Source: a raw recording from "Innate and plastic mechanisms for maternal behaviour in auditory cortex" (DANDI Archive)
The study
Pups away from the nest emit ultrasonic distress calls, and virgin females can learn to retrieve them while co-housed with a mother and litter. The authors imaged calcium in excitatory or inhibitory auditory cortex neurons of female mice during tones, pup calls and tempo-morphed calls, asking how much call sensitivity is innate and how experience and oxytocin shape it.

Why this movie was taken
It is one of many recordings, from a control for repeated imaging and call exposure: a pup-naive C57BL/6 virgin female, never co-housed with pups, on day 3 of 3 consecutive days. Calls with changed inter-syllable intervals were played; sound times are not stored. The file label includes 61f, listed as a prototypical call; the rest is unexplained. In vivo two-photon imaging, one grey panel: an unnamed calcium indicator in excitatory neurons, brighter as calcium rises with firing. About 3.9 frames/s (0.256 s apart), 0 to 58.62 s, an excerpt (raw frames 392-625 of 820). A 5-frame running mean (1.3 s) blurs fast changes; spatially smoothed, fixed contrast, no motion or bleaching correction. Fine flicker is photon noise. Scale not recorded; orientation may be rotated or mirrored.

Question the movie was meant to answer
Do excitatory neurons in a naive virgin's auditory cortex change in calcium while tempo-morphed pup calls are played, and if so which cells and when?

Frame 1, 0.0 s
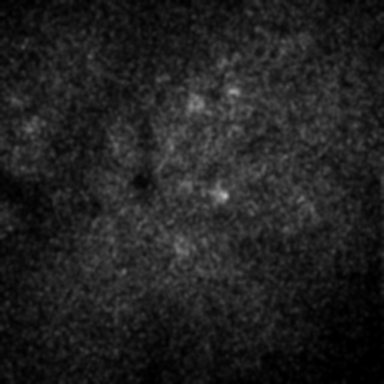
Excitatory neurons of the auditory cortex are at a mostly quiet baseline here, with only a few cell bodies standing out from a dim mesh of indicator-filled dendrites and axons, the neuropil. The dark gaps, including a small round one near the centre, are probably blood vessels, which carry no indicator.

These neurons receive sound-driven input from the thalamus and from one another, while local inhibition keeps their firing sparse. When a cell spikes, voltage-gated channels let calcium in and the indicator brightens; calcium is then pumped out and buffered, so the signal typically outlasts the spikes by a second or so. The experiment asks whether pup calls with altered syllable timing drive such rises in a female with no experience of pups. Any response would reflect innate tuning or three days of exposure to the sounds, not maternal learning.

The brightest soma has a compact body with short extensions that may be the bases of its dendrites. Two others lie together some distance away, one broad and faintly mottled, the other a small bright cap. One frame cannot tell whether these cells are firing or simply hold more indicator or resting calcium; only a rise and decay would show activity.

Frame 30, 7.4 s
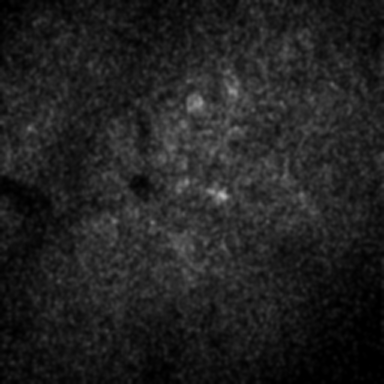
The excitatory neurons show no clear calcium transient over these seven seconds: the same few cells stay visible, and none makes a distinct rise and decay. The brightest soma dims slightly near 6 s and recovers, while a small neighbour beside it appears around 2.6 to 3.6 s, fades, and is back by 7.4 s.

The broad soma in the pair sharpens at about the same times as that neighbour. A shared burst of input could do this, but the dark vessel gaps also change outline, and vessels hold no indicator. The brain probably shifts slightly in depth with breathing or small movements, carrying cells in and out of the thin imaging plane.

At its sharpest, the broad soma looks like a rim around a dimmer centre, as expected if the indicator fills the cytoplasm but not the nucleus. The neuropil shows no sustained brightening either, so there is no sign of a strong population response. Weak or sparse firing could still be hidden by the averaging and noise.

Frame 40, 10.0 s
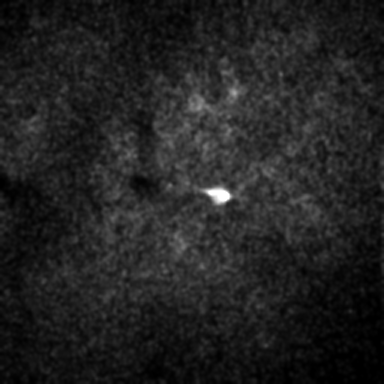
One excitatory neuron is firing strongly, giving the movie's first clear calcium transient. A weak brightening of its soma that began near 6.5 s peaks at about 7.7-8.2 s and is gone by 9.0 s, which could be a few spikes or a small depth shift. The soma then starts to rise by 9.2 s and is far above its baseline at 10.0 s, with its centre at the top of the display range. A climb this large and sustained probably reflects a burst or several closely spaced bursts rather than one spike, each letting in calcium faster than pumps remove it. The averaging stretches the onset.

Calcium also rises in a tapering process, probably a proximal dendrite, as expected when spikes spread back from the soma. The small neighbour noted earlier lies beyond the visible end of this process and does not brighten with the burst, so it is probably a separate cell.

The paired somata and neuropil do not brighten with it, so a shift in depth cannot explain the change and the activity is sparse. Without sound times, a call response and spontaneous firing remain equally possible.

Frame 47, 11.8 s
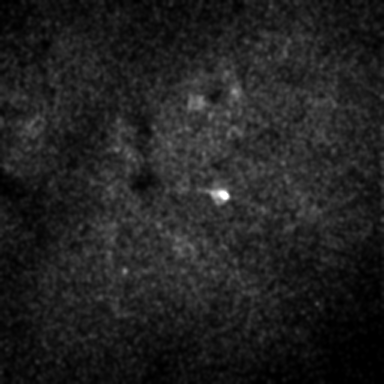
The neuron is now recovering from its burst, as pumps and buffers remove calcium faster than new spikes bring it in. The soma and process stay near the top of the display range until about 10.8 s, which hides the true peak, then dim from 11.3 s. By 11.8 s the process is only a faint thread and the near side of the cell body is dim, while a compact oval at the far side remains bright.

The process may clear sooner because thin dendrites have more membrane, and so more pumps, for their volume. The uneven decay could also come from a depth shift: from about 10.8 s a dark gap, probably a vessel, opens between the paired somata. A second, overlapping cell cannot be excluded.

Far from this neuron, a tiny spot more than doubles in brightness between 10.2 and 11.0 s and is fading by 11.8 s. A second, fainter spot a short way along rises and falls with it. Two beads changing together suggest a brief calcium rise in one thin process, perhaps an axon with boutons, although a process crossing the plane is not excluded. The paired somata and neuropil still show no matching transient.

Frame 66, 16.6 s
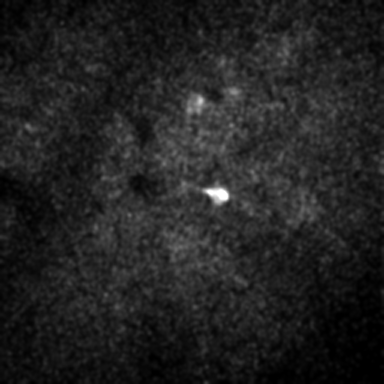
The same excitatory neuron clears its first calcium load in two steps, then fires a second strong burst. Its soma dims until about 12.0 s, brightens modestly again to about 12.8-13.3 s, then falls to a faint patch by 15.1 s. The oval, the middle and the lobe share this small second rise, so the cell probably fired a few extra spikes on the tail of the burst, although a depth shift could add to it. Calcium climbs again by 15.9 s, and by 16.6 s much of the soma and its process is at the top of the display range.

The process and compact oval brighten together as one continuous band, which favours a single cell over the second cell suggested earlier; the dimmer lobe beside them may be soma partly out of the plane.

The two strong rises begin roughly 6.5 s apart. Repeated sounds could drive this, but two events do not establish a rhythm. One edge of the broad paired soma also brightens at 16.6 s; because the nearby vessel gap sharpens too, a depth shift remains likely. The neuropil stays flat.

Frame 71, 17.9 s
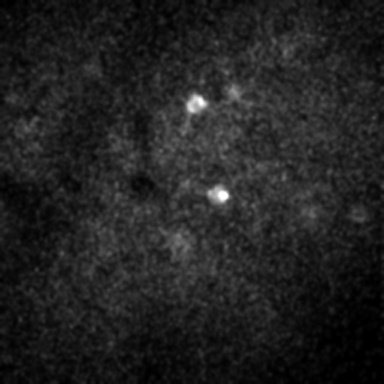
A second excitatory neuron, the broad soma of the pair, now has its own calcium transient while the first clears its second burst. The broad soma brightens steadily from 16.6 s to about 17.4-17.7 s, when it is roughly twice its baseline, then eases slightly. A thin process, probably a dendrite, appears beneath it from 16.9 s, as spikes spreading back from the soma would produce. The edge brightening I blamed on a depth shift was probably the start of this rise.

A third cell probably joins. A faint ring-shaped soma far to one side brightens over the same second and is about twice its baseline by 17.9 s, while the tissue around it stays level. A pure depth shift would not be expected to brighten two separated somata this much and spare their surroundings, though some movement may contribute. The partner soma changes little. The broad soma lags the first neuron by roughly half a second to a second and did not join its earlier burst, so shared sound drive is possible but unproven.

In the first neuron, the process again fades before the compact oval, now set against a rounder, dim body. That repeats the earlier decay, but depth shift or an overlapping cell remains possible.

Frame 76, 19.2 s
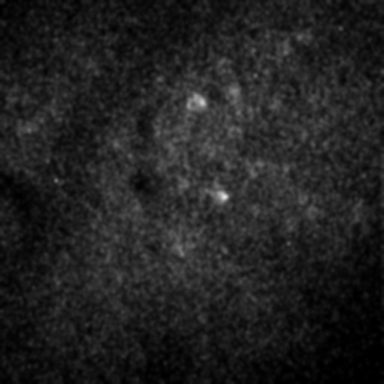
All three active neurons are now clearing calcium, with no sign of renewed firing. The broad soma dims steadily from 17.9 to 19.2 s and the thin process beneath it is lost by about 18.4 s. This rise and fall over a few seconds supports a real transient, probably from fewer spikes than the first cell fired. As it dims, its dark centre stays distinct, consistent with indicator excluded from the nucleus.

In the first neuron, the compact oval drops below the top of the display range and the rounder body beside it fades. A faint process stands out again by 18.9-19.2 s without the soma brightening, so a slight depth shift is likelier than new spikes.

The distant ring-shaped soma holds its peak to about 18.4 s and then dims gradually, slightly later than the broad soma. A smooth decline of this kind fits calcium clearance better than a jump out of the plane, so a small population event probably engaged at least these two cells.

Several tiny isolated spots appear at 18.4-18.7 s and persist at fixed positions. The averaging stretches one noisy frame to about 1.3 s, so these are probably noise rather than calcium.

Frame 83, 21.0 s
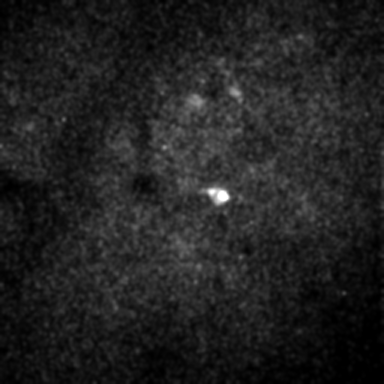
The first neuron fires a third strong burst, just after nearly clearing the calcium from its second. Its soma is dimmest at 19.7 s, begins to brighten by 20.0 s, and is at the top of the display range by 20.5–21.0 s. Fast calcium entry again outpaces the pumps.

The compact oval, the tapering process base and the dimmer lobe all rise together for the third time, and a thin thread now extends beyond the process. This further supports one cell with spikes invading its dendrite, although two tightly co-active neighbours remain possible.

The onsets are now about 6.5 and then 4 s apart, so there is no fixed rhythm. Irregular spontaneous bursting or only some sounds being effective would both fit.

The broad soma keeps dimming and loses its rim, while its partner becomes more compact. These opposite changes probably include a small depth shift. Neither cell shows a clear transient with this burst, and the neuropil stays flat, so the activity remains sparse.

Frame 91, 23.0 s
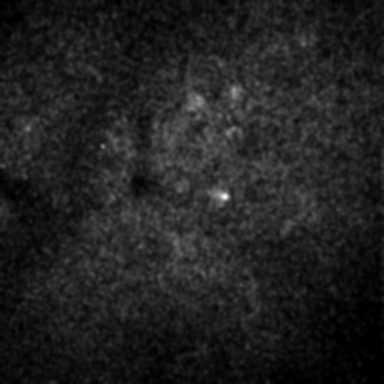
The first neuron stops its third burst and starts clearing the calcium. The soma and process are brightest around 21.2 s, hold near the top of the display range until about 22.0 s, then dim. As the averaging spreads the onset and the fall, firing probably ended by about 21.5 s.

The process and dimmer lobe have nearly faded by 23.0 s while the compact oval stays bright, the third decay in this order. Such repetition favours a real difference in clearance between compartments, or a second, slower-clearing cell, over a chance movement.

Part of the steep drop between 22.3 and 22.8 s may still be a depth shift, because a faint curved rim, probably the edge of another soma, emerges below the paired cells as the nearby vessel gap sharpens. The broad soma regains some definition but shows no clear transient, and its partner turns more diffuse. With the neuropil flat, this burst again recruited no visible neighbours.

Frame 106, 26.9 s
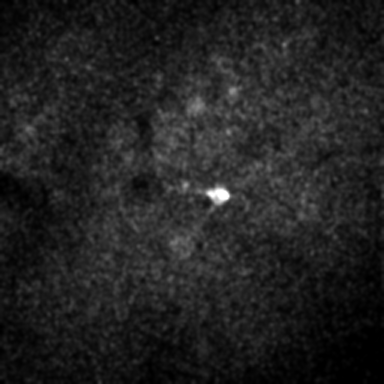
The first neuron finishes clearing its third calcium load, then fires a fourth strong burst. Clearance stalls between about 23.3 and 24.3 s, then the soma dims to a faint patch by 25.6-26.1 s. By 26.9 s most of the cell body and process is at the top of the display range, so fast calcium entry began at roughly 26.1-26.6 s.

Two thin processes now stand out, one continuing from the tapered base toward a small spot and another leaving the lower lobe. These are probably dendrites filled by back-spreading spikes, which strengthens the single-cell reading.

During the stall the lobe brightened clearly and the compact oval rose slightly, while the process base barely changed and the curved rim below the pair faded. A few extra spikes could have slowed the decay, or the cell shifted so that more of its lobe lay in the plane. My claim of faster clearance in the process is therefore weaker: at 23.0 s it was probably partly out of the plane.

Onset gaps of about 6.5, 4 and 6.5 s still show no fixed rhythm. The paired somata, the neuropil and a diffuse soma visible nearby since about 24 s do not join the burst.

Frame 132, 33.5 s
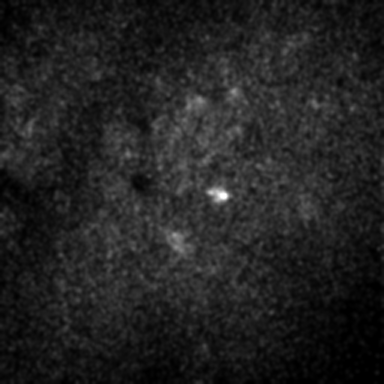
The first neuron fires a fifth strong burst before it has fully cleared the calcium from its fourth. Calcium from the fourth keeps nearly the whole cell body at the top of the display range at 27.9 s, then falls until mainly the compact oval stays bright at 29.2 s. By 30.2 s the soma and tapered process are filled again, and they remain so at 31.2 s. Clearance then dominates, with the process and lower lobe well below the oval by 32.5–33.5 s.

This onset, at about 29.2–30.2 s, follows the fourth by only 3–4 s, so the firing remains irregular. The unequal dimming recurs, but the process is still distinct at 33.5 s, so it does not always vanish first.

The paired somata show no matching transient. The diffuse soma nearby fades around 29–31 s, then returns and sharpens by 33.5 s. This could be a small calcium rise beginning or a depth shift; its later decay would help decide. The neuropil remains flat.

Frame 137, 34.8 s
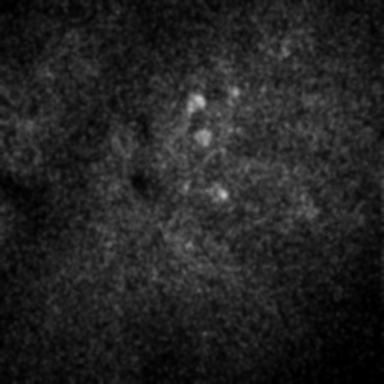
The first neuron is clearing calcium from its fifth burst, with no sign of new spikes. Its oval falls below the top of the display range and the process and lower lobe grow dim. They now lie around a darker middle, so they may all be cytoplasm around one nucleus, which favours the single-cell reading, although an overlapping cell is still possible.

Elsewhere, other excitatory cells become more visible. The diffuse soma that sharpened at 33.5 s loses its outline by about 34.3 s, so its brightening lasted only about a second or two, as a small calcium rise or a brief depth shift would. Just then a compact soma appears below the pair and is nearly twice its earlier brightness by 34.8 s, with a thin curved process, probably a dendrite, beneath it. The curved rim and the partner soma close by barely change, so this could be a calcium transient in one cell. The tissue also starts to move slightly at about 34.8 s, so a depth shift is not excluded.

The broad soma sharpens into a rim by 34.0 s, then brightens through 34.8 s while its partner barely changes. Calcium is probably rising in it as well, but only a decay without another shift would show that.

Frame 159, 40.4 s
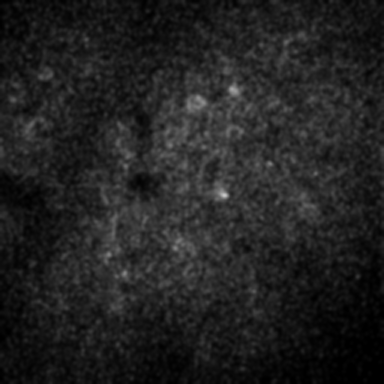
The first neuron has stopped bursting: at least 10 s have passed since its fifth onset, against earlier gaps of 3 to 6.5 s. Its oval stays modestly bright while the lobe and process fade and return. The oval dips at about 38.1 s and recovers by 39.4 s, but far below burst level, so a depth shift or a few spikes could explain it. Without sound times, this pause could mean ineffective sounds, adaptation or the end of a spontaneous run.

The broad soma probably has further calcium rises, weaker than its first. It dips near 36.1 s, peaks near 37.1 s with the thin process beneath it showing again, brightens once more near 39.2 s and is a faint ring by 40.4 s. Its fast drop after 37.4 s coincides with movement, so part of this is not calcium.

The compact soma below the pair holds its brightness to about 35.3 s and is almost gone by 36.1 s. This was probably a brief calcium transient from a few spikes, because in another recording of this field on the same day the same soma brightens twice as a clear ring around its nucleus while its neighbours stay steady.

A distant ring-shaped soma is about twice its usual brightness from 35 s, dips near 38 s and is brightest at about 40.2 s while its surroundings stay level, probably a slow calcium rise. At 40.4 s the beaded process seen near 10.5 s lights up again along its length. The neuropil stays flat.

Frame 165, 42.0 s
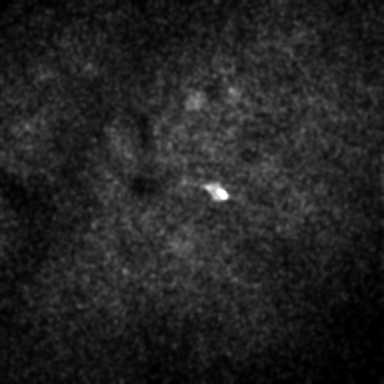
The first neuron ends its pause with a sixth strong burst, so the bursting had not stopped for good. Its soma is at its dimmest around 41.5 s, brightens by 41.7 s, and by 42.0 s calcium has driven the oval to the top of the display range. This onset comes about 12 s after the fifth, the longest gap so far. Effective sounds, recovery from adaptation or irregular spontaneous firing could all explain it.

The oval, lobe and tapered process rise together, again favouring one cell, but the oval leads in brightness from the start. Its longer persistence in earlier decays may therefore reflect a higher starting level as much as slower clearance.

The beaded process reaches its peak at about 41-41.5 s and is fading by 42.0 s, a second probable calcium event in that fibre. It leads the first neuron's burst here but trailed its first burst by about a second, so nothing ties the two together. The distant ring-shaped soma starts to dim, and the broad soma's rim blurs into a filled patch, which may be a small depth shift. None of this could account for so large a rise in one cell. The paired somata and neuropil again show no matching transient.

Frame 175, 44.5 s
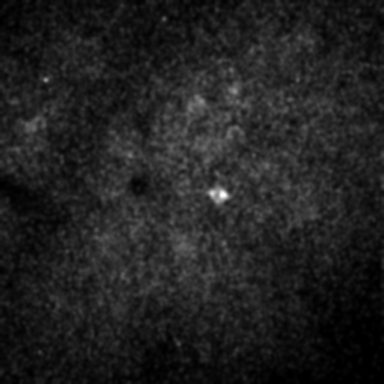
The first neuron completes its sixth burst and is now clearing calcium. Its oval, lobe and tapered process merge at the top of the display range by 42.5-42.7 s, then the lobe and process fall first, from about 43.3 s, and the oval shrinks to a small bright core by 44.5 s. Firing probably stopped near 42.5 s, so this was a short burst.

As calcium falls, the cell shows two bright ends, the oval and the process base, around a dimmer middle, with the lobe closing one side. This again fits indicator-filled cytoplasm around a nucleus, although two touching cells are not excluded.

Part of the drop is probably a depth shift: from about 43.8 s the curved rim seen near 23 s re-emerges below the pair, the round vessel gap sharpens and the broad soma loses definition. The rim's return with such a shift suggests a soma entering the plane, not firing. The paired somata and neuropil show no matching transient.

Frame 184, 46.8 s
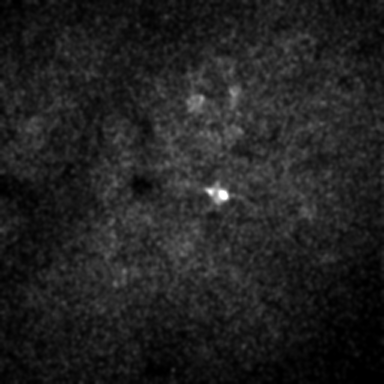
The first neuron fires a seventh burst before fully clearing the calcium from its sixth. Its soma and process base dim until about 45.6 s, then brighten by 46.1 s, and the oval is at the top of the display range at 46.6-46.8 s. This onset follows the sixth by only about 4 s, after the 12 s pause, so firing remains irregular.

Calcium now outlines several extensions: the tapered process, continuing as a faint thread at 46.1-46.6 s, a short stub on the upper side, and a thin process beyond the oval by 46.8 s. They are probably dendrites or an axon leaving one body. The lobe and middle stay well below the oval, so the burst may be weaker than earlier ones, or still building.

A different ring-shaped soma, near the edge of the field and not the one seen at 40.4 s, is brightest at about 45.1-45.6 s and fades by 46.8 s while its surroundings stay level. This could be a small calcium transient before the burst, or a cell crossing the plane. The broad soma's rim sharpens from 46.1 s, which may be a depth shift or a small rise. The neuropil stays flat.

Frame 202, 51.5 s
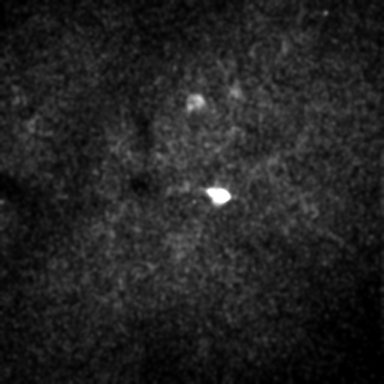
The first neuron fires a smaller burst and then an eighth strong one after only partly clearing its seventh. The seventh was the weaker kind, not one still building: the process base and lobe are already dimmer by 47.6 s and never fill, while the oval stays bright. Calcium then rises again from about 48.1 s to a low peak near 49.2 s, when the oval, the middle of the soma and the process base all brighten, and falls until 50.4 s. This is probably a short extra run of spikes, about half the size of the seventh burst. Calcium surges after 50.7 s, and by 51.5 s oval, lobe and process base are merged at the top of the display range. The strong onsets are about 5 s apart, so burst size varies as well as timing.

The merged outline again fits one tapering cell body, with spikes invading the base of its dendrite.

The broad soma follows a similar course: it brightens slightly at 48.4-49.2 s, fades by 49.9 s, then brightens through 51.5 s around its dark nucleus. Shared input is possible, but two cells dimming together near 50 s could also mean a depth shift, and the curved rim below the pair appears at 49.1-50.7 s and then fades. Its decay will help decide. The partner and neuropil stay flat.

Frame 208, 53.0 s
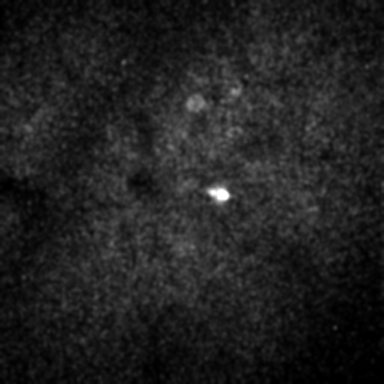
The first neuron has ended its eighth burst and is clearing calcium. The soma and process base stay merged at the top of the display range until about 52.2 s, then shrink. By 53.0 s the lobe is only a faint shoulder, and the oval and process base are again two bright ends with a dimmer notch between them. The faint thread beyond the process is lost by about 52.5 s. The notch returns in the same place as calcium falls, as one nucleus-containing body would show, though two touching cells would look similar.

The broad soma dims steadily from about 51.7 s but keeps its round outline and dark nucleus, so its earlier rise was probably a small calcium transient now decaying. It overlapped this burst, making shared input possible, but the cell did not join most other bursts. The test is not clean: the curved rim below the pair re-emerges from about 52.0 s and the partner sharpens into an arc, so depth has probably shifted too. The neuropil stays flat.

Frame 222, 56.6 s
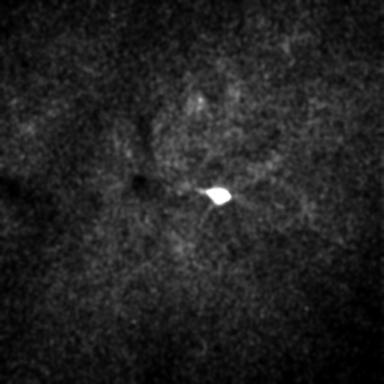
The first neuron clears most of the calcium from its eighth burst, then fires a ninth that is among the strongest so far. Oval, lobe and process base dim together until about 54.8 s. Calcium is rising by 55.3 s, and the whole cell body is at the top of the display range by 56.1-56.6 s. The onset gap is roughly 4 s, within the earlier irregular range.

The filled soma now has one angular outline, with a thick tapered process, a long thin process leaving the lobe and a fainter one beyond the oval. This layout, with the lobe giving rise to its own process, makes one multipolar neuron with several dendrites by far the likeliest reading, although one thin process could be an axon.

A diffuse oblique band beside the cell brightens by about a quarter as the burst builds. The same band also brightened with several earlier strong bursts, including the first, fourth, fifth and eighth, so it is probably another dendrite of this neuron lying slightly out of the plane. Active local neuropil is the alternative. The broad soma loses its round outline and turns mottled, with no clear transient, and the curved rim fades, then reappears as a small ring at 56.1 s; a depth shift probably explains these weak changes.

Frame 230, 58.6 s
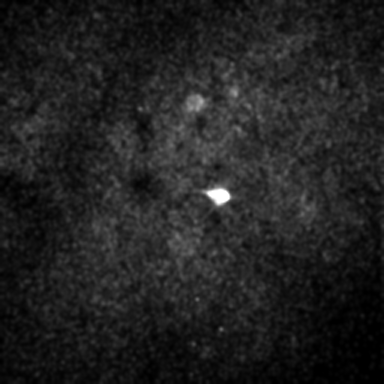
The first neuron keeps its calcium high from the ninth burst to the end of the excerpt, after a modest early decline. Its soma core stays at the top of the display range from about 56.1 to 58.6 s, longer than in most earlier bursts. The lobe and process base, which are not clipped, peak at about 56.6-57.1 s, fall until about 57.9 s and then hold nearly level, so clearance began but some firing probably continued. The tapered process thins and the process beyond the oval is lost over the same interval, although a depth shift would do the same.

The diffuse band beside the cell fades by about 57.9 s, together with the lobe and faster than the soma core. This fits a thin dendrite clearing its calcium early, though it could also be leaving the plane.

The broad soma dims until about 57.9 s, then returns as a filled disc without its dark nucleus while new dark gaps open beneath it. The plane has probably moved to the cell's cap, but the excerpt ends before a decay could test for a transient.

Over this minute, one neuron fired nine irregular bursts and a few smaller ones, the broad soma a few weaker rises, and at least two other somata and one beaded process probably one or two each. Without sound times, none can be called a response.

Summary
Excitatory auditory cortex neurons spike when sound-driven and recurrent input outweighs local inhibition. Each spike admits calcium and brightens the indicator, then pumps and buffers clear it over seconds. Here that activity was sparse and dominated by one cell. After about 9 s of near quiet, one neuron fired nine bursts, with onsets near 9, 16, 20, 26, 29-30, 42, 46, 51 and 55 s, and smaller rises peaking near 13 and 49 s. Burst size varied: the seventh never filled the whole soma, while the ninth kept the soma core at the top of the display range from 56.1 to 58.6 s. Calcium often rose again before the previous load had cleared. Strong bursts outlined processes, probably dendrites entered by back-spreading spikes. A second neuron, the broad soma, doubled in brightness at 16.6-19.2 s and rose more weakly near 34-40 s and 48-53 s. Other probable transients were brief or faint: a distant ring-shaped soma with the broad soma at 17-19 s, a compact soma at 34-36 s, another ring-shaped soma at about 34-43 s, and a beaded process near 11 and 41 s. The partner soma and most neuropil showed no clear transient. Some cells still came and went as the brain shifted in depth.

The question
The movie answers this partly. It shows that at least one excitatory neuron changed its calcium strongly and repeatedly: it is dim at 0.0 s, bright at 17.9 s and filled at 58.6 s, with partial clearance at 33.5 and 44.5 s. The broad soma changed too, most clearly at 17.9 s, and a few other cells probably did so once or twice. The movie does not show that calls drove any of them. Sound times are missing, and onset gaps of about 3 to 12 s show no fixed rhythm, so call responses and spontaneous firing both remain possible. Averaging and movement could hide weak responses in other cells. One animal on day 3 cannot separate innate tuning from repeated exposure.

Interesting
1. One neuron dominates the visible activity, and it does so again in another recording of this field on the same day, so this is not a chance run. Sparse firing is expected: in awake rat auditory cortex, sounds drive high rates in under 5% of neurons at any instant (PMC2214813). This cell could be selective for these sounds, unusually excitable, or altered by high indicator levels. The dominance is clear, the cause unknown. Aligning raw traces to sound times, adding silent trials and checking for a nucleus filled with indicator, a sign of overexpression, would help separate these.

2. As calcium falls, this cell shows a bright oval and process base around a dimmer middle (44.5 s). This probably reflects cytoplasm around a nucleus, with the oval thicker, better centred in the plane or slower to clear. I am fairly confident it is one cell, but not that clearance differs. A depth stack, a nuclear marker and unclipped traces from each compartment would test this.

3. The broad soma's largest rise, near 17 s, coincided with a transient in a distant ring-shaped soma and followed the first neuron's second burst; another rise, near 51 s, overlapped its eighth. This could mean occasional shared input, though the broad soma did not join most other bursts. Confidence is low, given so few events and the movement. Motion-corrected cross-correlation against shuffled times, over the full recording, would test for coupling beyond chance.

